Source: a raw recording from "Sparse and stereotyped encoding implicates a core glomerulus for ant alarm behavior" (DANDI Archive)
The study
The authors image odour-evoked calcium in the antennal lobe, the first smell centre of the brain, in living clonal raider ants. They ask how alarm pheromones are represented across its glomeruli and how alike this is between individuals. The collection covers alarm pheromones, general odorants and a paraffin oil control.

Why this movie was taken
It is one trial of many, not chosen for what it shows. A worker 98-104 days into adulthood received the alarm pheromone 6-methyl-5-hepten-2-one (0.75%) from 2.3 to 7.3 s. Olfactory sensory neurons express GCaMP6s (ObirOrco-QF2, 15xQUAS-GCaMP6s), brighter when calcium rises; their axons end in the glomeruli. Right antennal lobe, two-photon; up is given as lateral and right as anterior, but the picture may be rotated or mirrored. Left: fluorescence, dim planes brightened up to 5-fold. Right: rise over the first two volumes, black 0% or less to white +243%; falls are not shown, and movement or depth drift can cause speckle, patches or bright edges. Maximum projection of 8 of 33 planes (35-140 µm deep, 15 µm apart), so depth is lost. 40 volumes, about 1.2 s apart, 0-47.18 s; 0.385 µm per pixel. Sideways shifts were corrected; depth drift and bleaching were not.

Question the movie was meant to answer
Does fluorescence in the antennal lobe change around the odour, and if so where, when and for how long?

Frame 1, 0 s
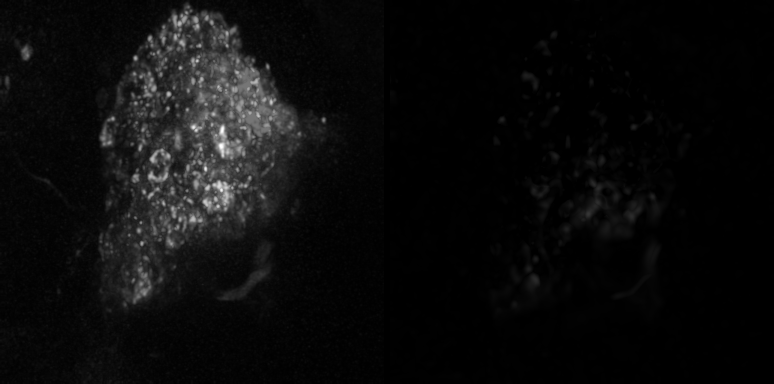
The antennal lobe is at rest, about two seconds before the alarm pheromone arrives. Olfactory sensory neurons in the antenna send axons here. In insects generally, neurons expressing the same odorant receptor converge on one or a few glomeruli, where they synapse onto projection neurons and local interneurons; clonal raider ants have roughly 500 glomeruli. When an odorant opens the receptor-Orco channels, spikes travel to the terminals and calcium enters, so a GCaMP6s rise here reports mainly sensory input rather than the lobe's output. The experiment asks which glomeruli 6-methyl-5-hepten-2-one recruits, and for how long.

The resting lobe already glows as a dense field of puncta, probably axon terminals and small axon bundles, with a few ring-like profiles. In honeybees, sensory terminals occupy the outer shell of each glomerulus, which could explain such rings. Their brightness mixes reporter amount, terminal density and resting calcium, so it does not identify active glomeruli.

The rise map is nearly empty, as expected for a volume that helps define its own baseline. Its faint blotches and rings, concentrated at one side of the lobe, may be slight tissue movement or spontaneous activity; one volume cannot separate these, and neither can be an odour response yet.

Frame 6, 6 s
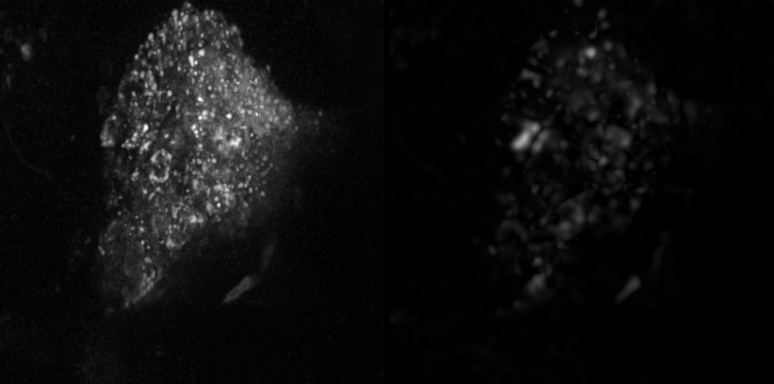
Sensory terminals at a few small sites may be starting to respond to the alarm pheromone, but tissue movement keeps this provisional. The strongest GCaMP6s rise is a compact patch at the edge of the lobe that would be posterior if the stated orientation holds. It appears about when the odour valve opens, fades in the next volume, then returns and is brightest now, with a weaker streak beside it. A receptor-driven calcium rise in one glomerulus could do this, though such an early start followed by a dip also suits terminals shifting in depth. A smaller spot near the lateral tip appears after onset and persists over three volumes, so it is a better-timed candidate. A broader rise in the middle of the lobe also begins after onset and builds to about +44% by 6 s. It barely exceeds the brightest mottling, so it too is provisional.

The weaker mottling elsewhere is less convincing. A strand outside the lobe keeps changing shape, even before the odour, and the patches on the lobe's medial side were already present at 0 s. Most of the lobe shows no strong, sustained rise.

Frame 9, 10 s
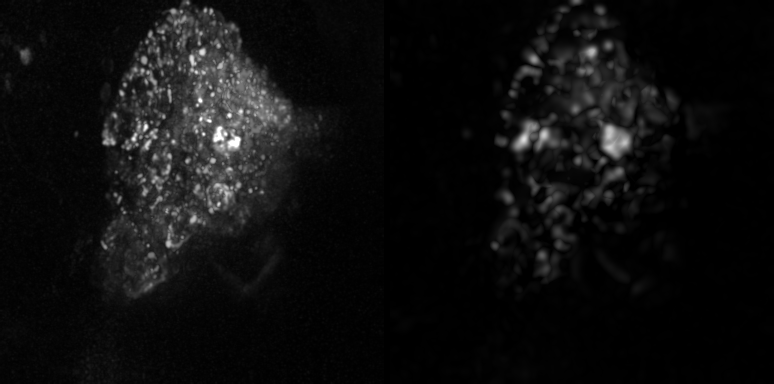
Sensory terminals in one compact, probably glomerulus-sized region in the middle of the lobe, about 11 µm across, now give the best candidate response to the alarm pheromone. Their GCaMP6s rise was already faint at 6 s, builds over successive volumes and is strongest now, about 2.5 s after odour offset. The same cluster of terminals brightens in the fluorescence itself. Such a rise fits one receptor class being driven. Lingering odour and GCaMP6s's slow kinetics could explain the late maximum, but movement may add to it. The latest step coincides with stronger mottling across much of the lobe, while ring-like profiles appear and fade, as expected if tissue shifts in depth.

The other candidates are less steady. The posterior-edge patch dims at 8 s and returns, and the spot near the lateral tip nearly vanishes before reappearing, which weakens both as steady odour responses.

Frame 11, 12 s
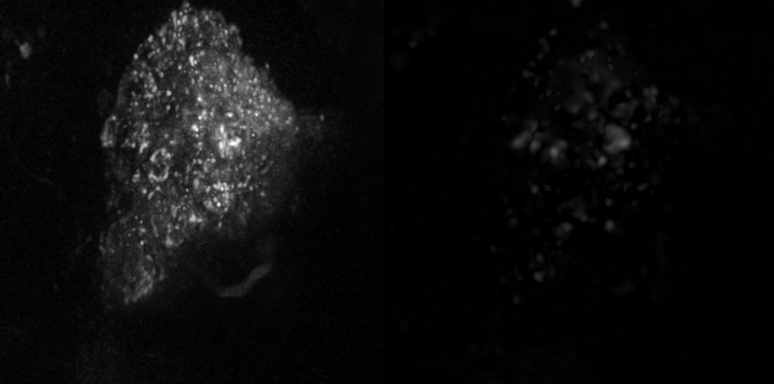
The central group of sensory terminals remains the best candidate for a pheromone response, but part of its apparent surge was probably movement. Its GCaMP6s rise peaks at 11 s, then falls sharply by 12 s. Mottling across the whole lobe collapses in the same step, and the puncta and ring-like profiles in the fluorescence rearrange. Many separate receptor classes are unlikely to lose calcium together in about a second. More likely the tissue shifted back toward its starting depth, perhaps pulled by muscle or other motion in the head; the strand outside the lobe also changes shape.

The central region still stands above baseline after this shift, nearly 5 s after odour offset, and its terminals remain a bright cluster. Its rise is about what it was at 7 s, in a similar tissue position, although the mottling is now less than half as strong. That favours a real, smaller calcium rise. The posterior-edge patch also dims and changes shape, with a second spot persisting just inside it, so its response remains uncertain.

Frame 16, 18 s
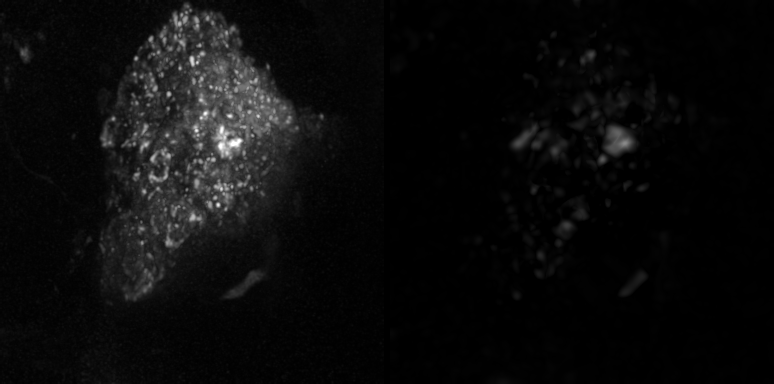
Sensory terminals in the central region still hold raised calcium more than 10 s after odour offset, which strengthens the case for a real, long-lasting response. Their GCaMP6s rise shrinks until 15 s, then regrows from 16 s, when most of the lobe's mottling is low, and stays strong at 18 s as a brief lobe-wide surge at 17 s subsides. At 17 s the puncta lie almost exactly as they did at 7 s, yet the central rise is about twice as large while mottling is weaker. At 18 s they lie close to where they were at 12 s, and the rise is about half as large again. Movement therefore explains the regrowth poorly, although local depth drift could still change the patch's size. The decay suggested at 12 s lasted only until 15 s. Pheromone lingering around the antenna or slow receptor deactivation could prolong firing, but neither is tested here, and spontaneous activity could explain the regrowth.

The posterior-edge group also stays above baseline throughout, so it may contain active terminals. However, its sharp peak at 17 s coincides with the surge and is lost by the next volume, and it was nearly as bright at 7 s in the same position, so movement probably drives that peak. Most other glomerular territory shows no sustained rise.

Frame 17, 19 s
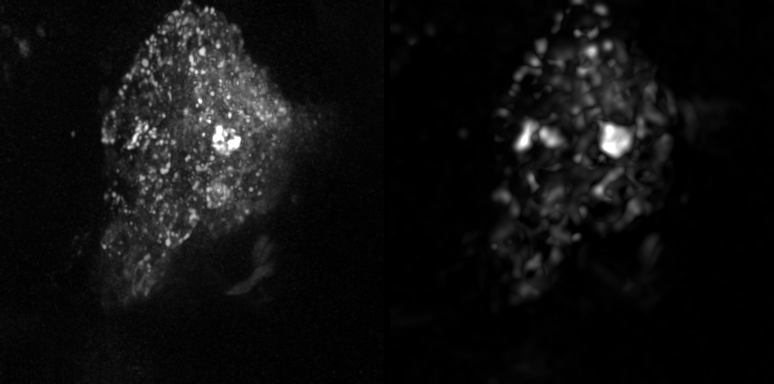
The antennal lobe has most likely shifted in depth again, so the sudden brightening of its sensory terminals cannot be read as a fresh calcium surge. Within one volume, about 12 s after odour offset, the GCaMP6s rise jumps in the central region and in two neighbouring groups at the posterior edge, while mottling spreads over the whole lobe. The terminals themselves rearrange: a ring-like profile near the posterior side disappears, another emerges just medial to the central cluster, and the strand outside the lobe takes a new, forked shape. With planes 15 µm apart, a small shift could bring more of a glomerulus into an imaged plane and exaggerate its rise.

The tissue is now nearly where it was at 11 s, which allows a fairer comparison. Mottling and the posterior-edge pair are about as bright as they were then, so the pair's level mostly follows tissue position and its response stays doubtful. The central rise is somewhat stronger than at 11 s and reaches the top of the display range. Its calcium is therefore probably at least as high as it was just after the odour, though its size is uncertain.

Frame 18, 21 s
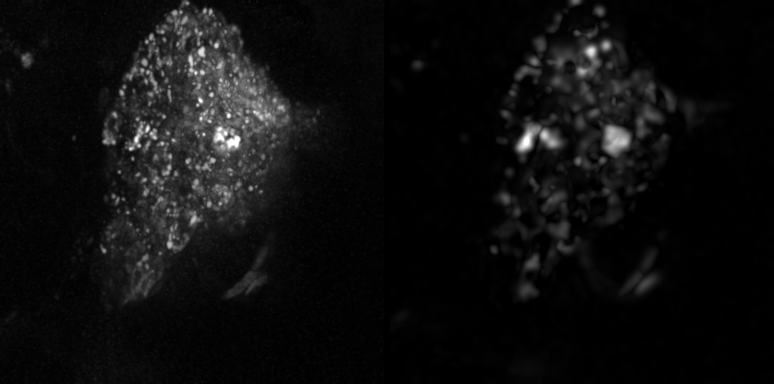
Sensory terminals in the central region still hold raised calcium about 13 s after odour offset, but their GCaMP6s rise drops clearly within this one volume. The patch keeps nearly the same outline, which would fit falling calcium. The tissue is also still moving, though: the ring-like profile medial to the cluster is gone, part of the cluster itself dims, and the strand outside the lobe splits into parallel streaks. Some of the loss is therefore probably terminals leaving an imaged plane.

The two posterior-edge groups behave differently. The outer one stays almost as bright and the inner one dims only modestly, so the outer now exceeds the central region. This separation weakens my view at 19 s that the pair merely follows lobe-wide surges. They could contain active terminals of other receptor classes, or a local depth shift could favour that edge. Two small spots near the lateral tip also stand out more, but the mottling around them has rearranged too, so they remain provisional.

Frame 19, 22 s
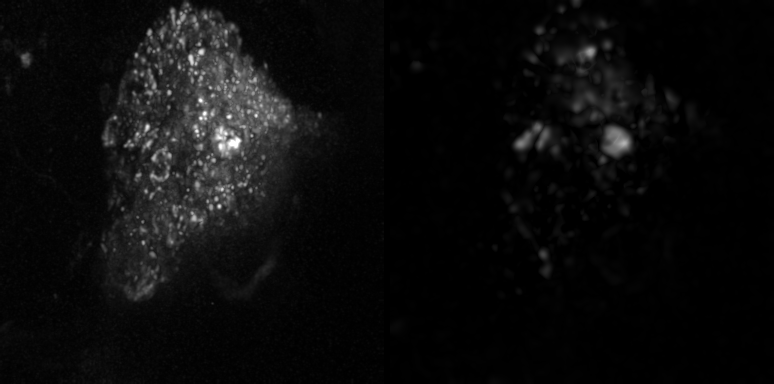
Sensory terminals in the central region still hold raised calcium nearly 15 s after odour offset, and this volume tests that well because the lobe has probably moved back toward its starting depth. Mottling collapses by more than half across the lobe, a ring-like profile reappears near the posterior side, where one vanished at 19 s, and the strand outside the lobe fades. Yet the central GCaMP6s rise dims by only about a quarter and keeps a compact, rounded, glomerulus-sized outline, so movement alone explains it poorly.

The posterior-edge pair dims more and narrows into two parallel bands, and its outer member loses the lead it had at 21 s. That lead was therefore probably mostly movement, not independent activity as I suggested. Still, both bands outlast the mottling, which favours some raised calcium there. One spot near the lateral tip persists, dimmer, while its neighbour almost fades. A weak, diffuse rise between the tip and the central region could be broad low-level input or residual depth mismatch.

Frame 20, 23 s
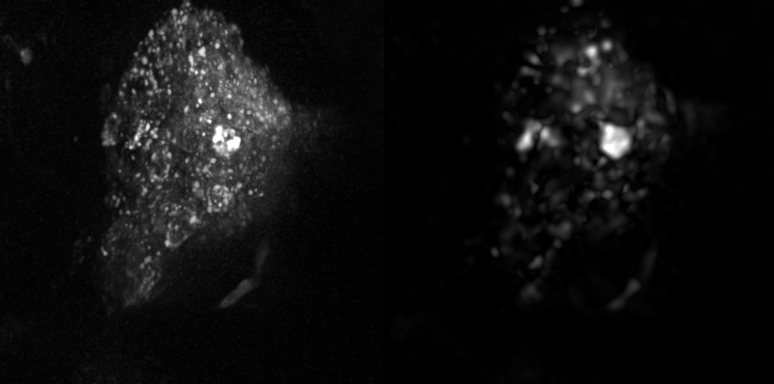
The antennal lobe has most likely moved in depth again, so the sharp brightening of its central sensory terminals, about 16 s after odour offset, is not good evidence of a new calcium influx. Their GCaMP6s rise jumps within one volume as mottling returns across the lobe. The posterior ring-like profile fades, one reappears medial to the central cluster, and the strand outside the lobe returns. Much the same rearrangement came with the surge at 19 s, so the tissue may be swinging between two positions, perhaps through muscle or other motion in the head.

The central terminals stay raised in both positions, which favours persistent calcium in one glomerulus. They now form bright puncta around a dimmer middle, as expected if they occupy a glomerulus's outer shell. The drop at 21 s therefore probably reflected movement more than falling calcium.

The posterior-edge pair and both lateral-tip spots brighten too, but the pair's inner member changes shape, so neither adds independent evidence of a response.

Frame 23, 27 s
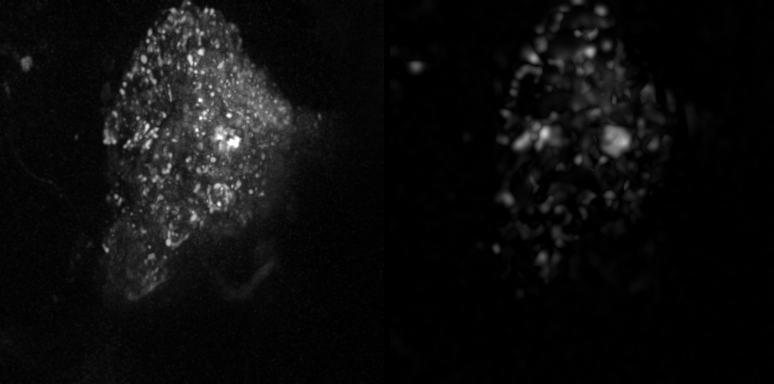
Sensory terminals in the central region hold raised calcium until about 18 s after odour offset, then lose much of their GCaMP6s rise within one volume. From 23 to 25 s the rise stays near its maximum while the ring-like profile medial to it weakens and the strand outside the lobe keeps changing shape, so persistent calcium is still the best explanation.

The drop at 27 s is harder to read. The central outline barely changes and GCaMP6s could decay this fast, but the outer posterior-edge group, the lateral-tip spots and the diffuse rise between tip and centre dim in the same step. Shared movement therefore probably contributes. The inner posterior-edge group dims less and now leads its partner, another reversal that fits a local depth shift.

A hooked chain of spots along the posterior-lateral margin persists from 24 to 27 s. It has almost the same shape as in the surges at 10, 19 and 21 s, so it probably marks a tissue position the lobe keeps returning to, not new calcium. This supports the swinging I suggested at 23 s. A spot outside the lobe also strengthens, as it did briefly at 2 s, and is probably shifting tissue as well.

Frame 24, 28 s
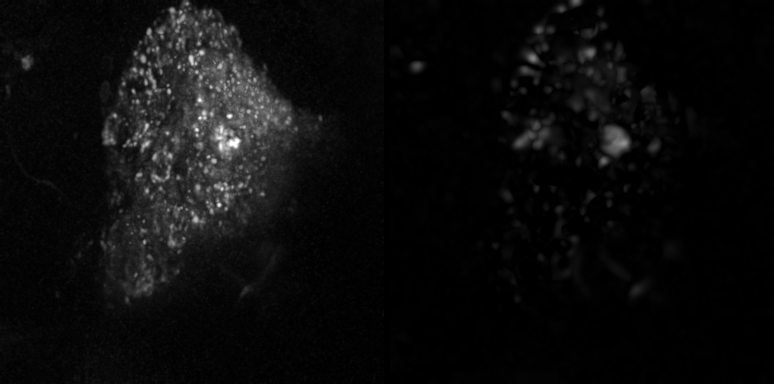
Sensory terminals in the central region still hold raised calcium about 21 s after odour offset, in another volume where most of the lobe falls back toward baseline. The mottling collapses, most clearly across the medial half, and the ring-like profile medial to the cluster breaks into separate puncta. This resembles the shift at 22 s, so the tissue has probably moved partway back toward its starting depth, though the strand outside the lobe is still displaced and now forked. The central GCaMP6s rise dims only modestly and keeps its rounded outline, which again favours persistent calcium in one glomerulus, perhaps slowly declining.

The inner posterior-edge group fares worse: it fragments into several dim spots and loses the lead it held at 27 s, so movement probably created that lead. The chain along the posterior-lateral margin also breaks up. A small spot touching the medial side of the central region brightens, but with terminals rearranging around it, one volume cannot establish a new response.

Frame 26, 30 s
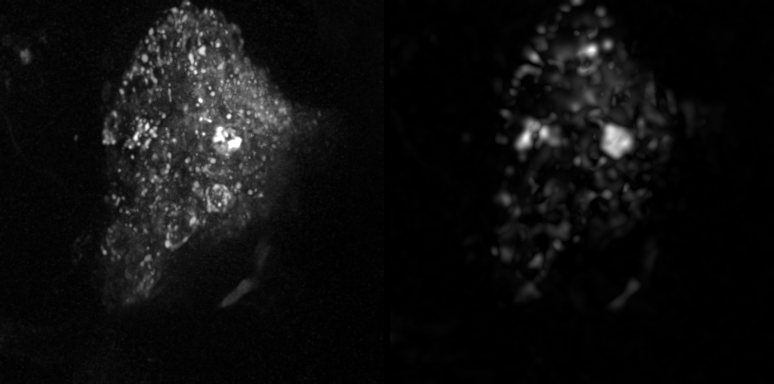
Sensory terminals in the central region still hold raised calcium nearly 23 s after odour offset, and this interval tests that well. At 29 s the lobe comes back toward its starting depth, close to the position it held at 22 s: mottling nearly vanishes and the posterior ring-like profile is clear, yet the central GCaMP6s rise dims by only about a fifth and keeps its rounded outline. This is strong support for lasting calcium in one glomerulus. Its level, about +73%, is roughly a third below that at 22 s, so calcium has probably eased in between.

The sharp brightening at 30 s is probably movement again. Mottling returns across the lobe, the posterior ring gives way to one medial to the central cluster, and the strand outside the lobe thickens and moves. The lobe is then close to where it was at 23 s, and the central rise is again somewhat weaker than it was there. The posterior-edge pair surges in the same step, though it too stayed faintly raised at 29 s. These returns favour swinging between positions.

A lateral-tip spot brightens at 29 s while the mottling falls, so it may contain active terminals. The small spot beside the central region fades, so it was probably not a new response.

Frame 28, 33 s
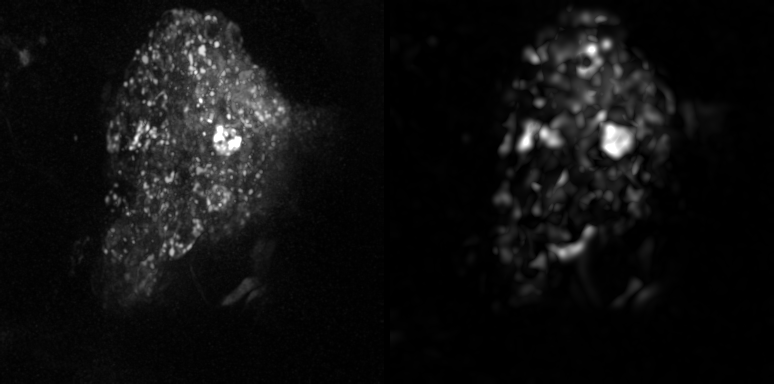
Sensory terminals in the central region still hold raised calcium about 25 s after odour offset, but a gain is not established. Their GCaMP6s rise brightens by about a fifth at 31 s, while the strand outside the lobe and the ring-like profile medial to the cluster hardly change. However, the mottling, the inner posterior-edge group and one lateral-tip spot brighten by about a third or more in the same step. A slight depth shift shared by the lobe therefore explains it at least as well as renewed firing, in the centre and at the posterior edge alike.

At 33 s the tissue clearly moves: the lateral tip flattens and draws inward, the strand splits, and coarser mottling spreads. A bright crescent at the anterior-medial margin and a new spot beyond the posterior-edge pair appear in the same step, so both are probably displaced edges. The central rise keeps its outline, but it is at the top of the display range, so a change in strength could be missed. This new arrangement means the lobe is not simply swinging between two positions, as I favoured at 30 s.

A ring of raised signal near the lateral tip strengthens by 31 s and persists; it could be a glomerulus's outer shell or a displaced terminal.

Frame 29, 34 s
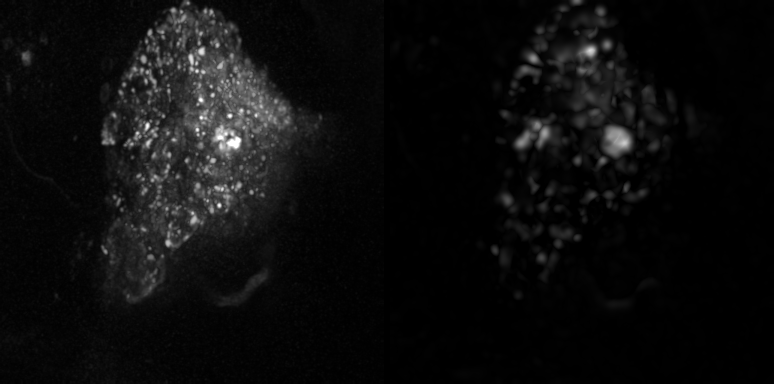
Sensory terminals in the central region still hold raised calcium about 27 s after odour offset, even as the lobe makes one of its largest changes of shape so far. The lateral tip, flattened at 33 s, is pointed again and moves outward, the anterior margin bulges, and a ringed, probably glomerular, profile becomes clear at the medial end while the one medial to the central cluster disappears. Despite this, the central GCaMP6s rise dims but keeps its rounded, glomerulus-sized outline. Mottling falls in the same step, so movement probably explains much of the dimming, though some calcium decay is possible.

The anterior-medial crescent and the spot beyond the posterior-edge pair both vanish, supporting the view that they were displaced edges. The pair itself dims and narrows into two slanted bands, so its response stays uncertain. The ring near the lateral tip breaks up, leaving mainly one spot, which makes displaced terminals likelier than an active glomerulus's shell.

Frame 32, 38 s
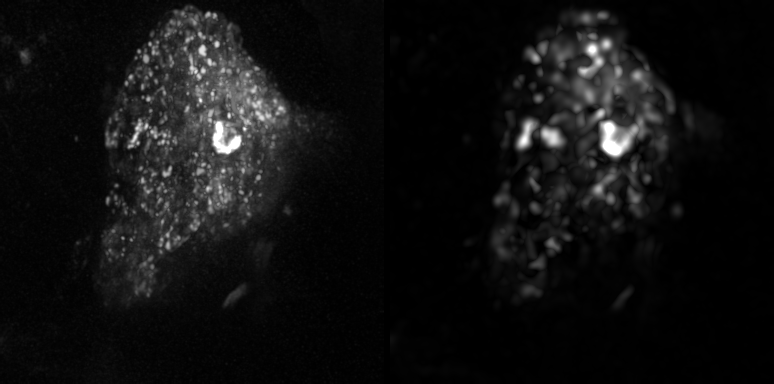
Sensory terminals in the central region may gain calcium again, about 29 s after odour offset. Between 34 and 36 s, the strand outside the lobe shifts and then returns almost to its earlier shape, and the puncta and medial ringed profile largely match. Yet the central GCaMP6s rise grows by about two thirds with nearly the same outline, and the same terminals brighten in the fluorescence. Mottling also grows by about half, so a slight depth shift probably contributes and the size of any gain is uncertain. Still, the rise is as strong as at 23 s, when the tissue lay in a similar position. The slow decline I considered at 28 s has therefore not continued; renewed or fluctuating sensory firing is likelier, whether pheromone-driven or spontaneous.

At 38 s the lobe clearly moves: mottling spreads, the medial ringed profile is lost, and the strand shortens. The central terminals now form a crescent around a dimmer middle, as expected if the shift cuts a glomerulus's outer shell differently. Their further brightening, and the posterior-edge pair's separation into two bright patches, are therefore not firm evidence of new calcium.

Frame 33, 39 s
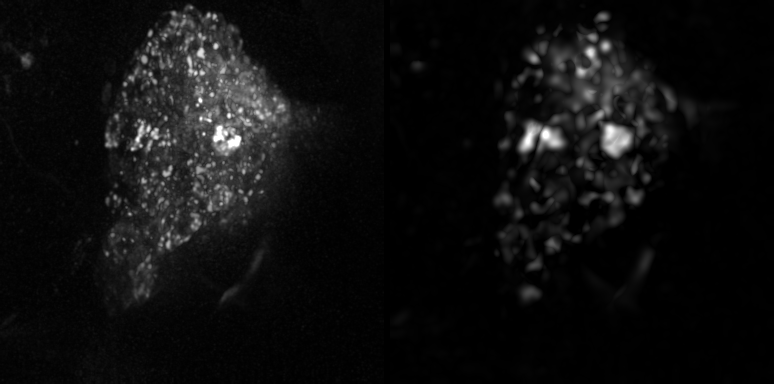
Sensory terminals in the central region still hold raised calcium about 32 s after odour offset, while the lobe moves again. The crescent seen at 38 s fills into a compact, glomerulus-sized patch, and its brightest lower edge dims. Terminals probably shifted back into the imaged planes, since the ringed profile at the medial end reappears and the strand outside the lobe lengthens and curves in the same step. This supports reading the crescent as a different cut through one glomerulus, so the dimming is not good evidence of falling calcium.

The posterior-edge pair stays strong although mottling eases in places, including at the lateral tip. Its inner group brightens on the side facing its partner, leaving only a thin dark gap. That modestly favours active terminals there, in adjoining glomeruli or two parts of one, but the changed shape means movement probably contributes. The diffuse rise between tip and centre persists, still ambiguous between weak input and depth mismatch.

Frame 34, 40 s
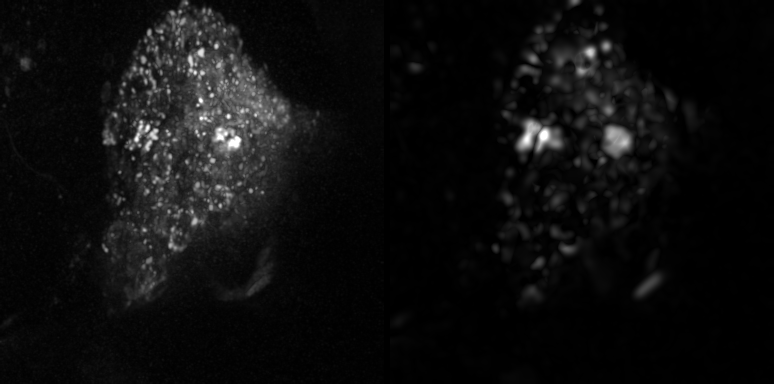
Sensory terminals in the posterior-edge pair now give some of their best evidence for raised calcium, about 33 s after odour offset. Mottling falls across much of the lobe, yet both groups stay strong and keep the thin dark gap between them. At 22, 28 and 34 s the pair dimmed clearly as mottling fell, so its persistence here makes movement a less complete explanation. The inner group dims on the side away from its partner, though, so local movement may still shape it. Its lead over the central region also needs caution, since similar leads at 21 and 27 s did not last.

The central terminals lose GCaMP6s signal but keep their rounded, glomerulus-sized outline. Calcium may be falling, but the lateral tip moves outward and the strand outside the lobe bends in the same step, so depth change probably contributes. The diffuse rise between tip and centre fades with the mottling, which favours depth mismatch over weak sensory input.

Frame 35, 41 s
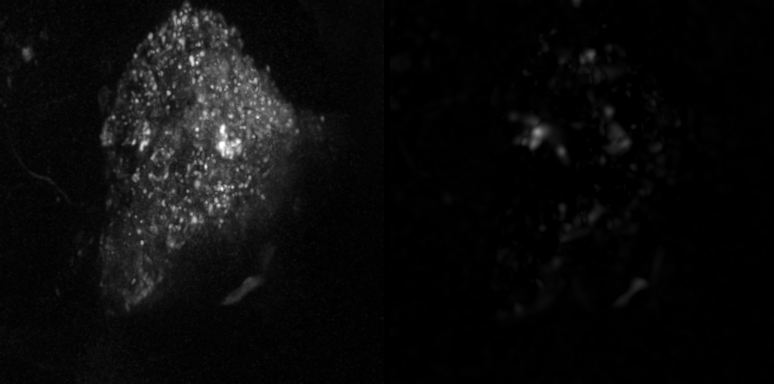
Sensory terminals in the central region keep only a weak calcium rise about 34 s after odour offset, as the lobe shifts again and much of its mottling collapses. Unlike the low-mottling volumes at 22 and 29 s, when this region dimmed only slightly, its GCaMP6s rise now falls steeply and the rounded outline becomes an uneven wedge. Calcium may be declining, and the indicator can decay this fast, but the terminals still form the brightest cluster in the fluorescence, rearranged into a taller shape. The medial ringed profile fades and the strand outside the lobe changes shape, so depth movement probably accounts for part of the loss.

The posterior-edge pair dims sharply too and loses its thin dark gap, leaving one main patch with a slanting, spotted extension. It still outshines the central region, so some raised calcium remains possible, but this collapse weakens the support I gave the pair at 40 s. One lateral-tip spot also persists, much dimmer.

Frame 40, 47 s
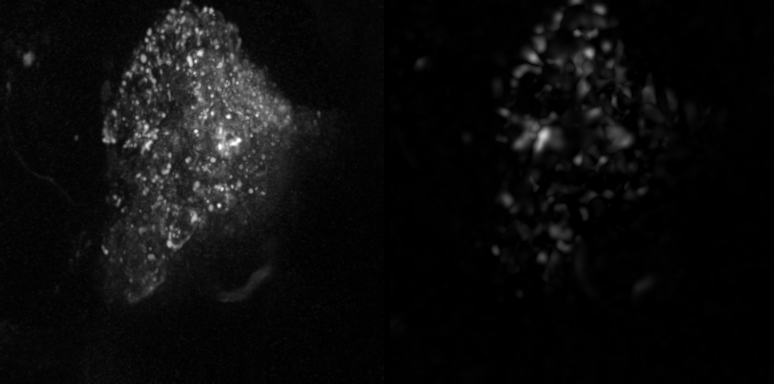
Sensory terminals in the posterior-edge pair give some of their best evidence of raised calcium at 42 s, so I discounted them too far at 41 s. Mottling nearly vanishes then, suggesting the lobe is close to its starting depth, yet both bands stay clearly raised. The central region falls to a faint outline, so its calcium had probably dropped near baseline about 35 s after odour offset.

The central GCaMP6s rise then regrows into a rounded patch at 44 s and peaks at 46 s. There it exceeds its level at 28 and 29 s, when the lobe lay in a similar position, so renewed firing probably contributes, although mottling is slightly higher too. It dims at 45 and 47 s as mottling spreads, so the lobe is still swinging in depth. Movement is not the whole story: at 27 and 34 s the puncta lay much as they do at 47 s, and the central rise was more than twice as strong. Its calcium has therefore probably fallen.

The inner posterior-edge group brightens sharply at 47 s, but the lateral-tip spots brighten with it. It is no brighter than at 27 s in much the same position, so this step is probably movement, not a local calcium gain.

Activity that outlasts the odour is therefore likely in the centre and possible in the pair, but fluctuations this late, in one trial, cannot be firmly attributed to the pheromone.

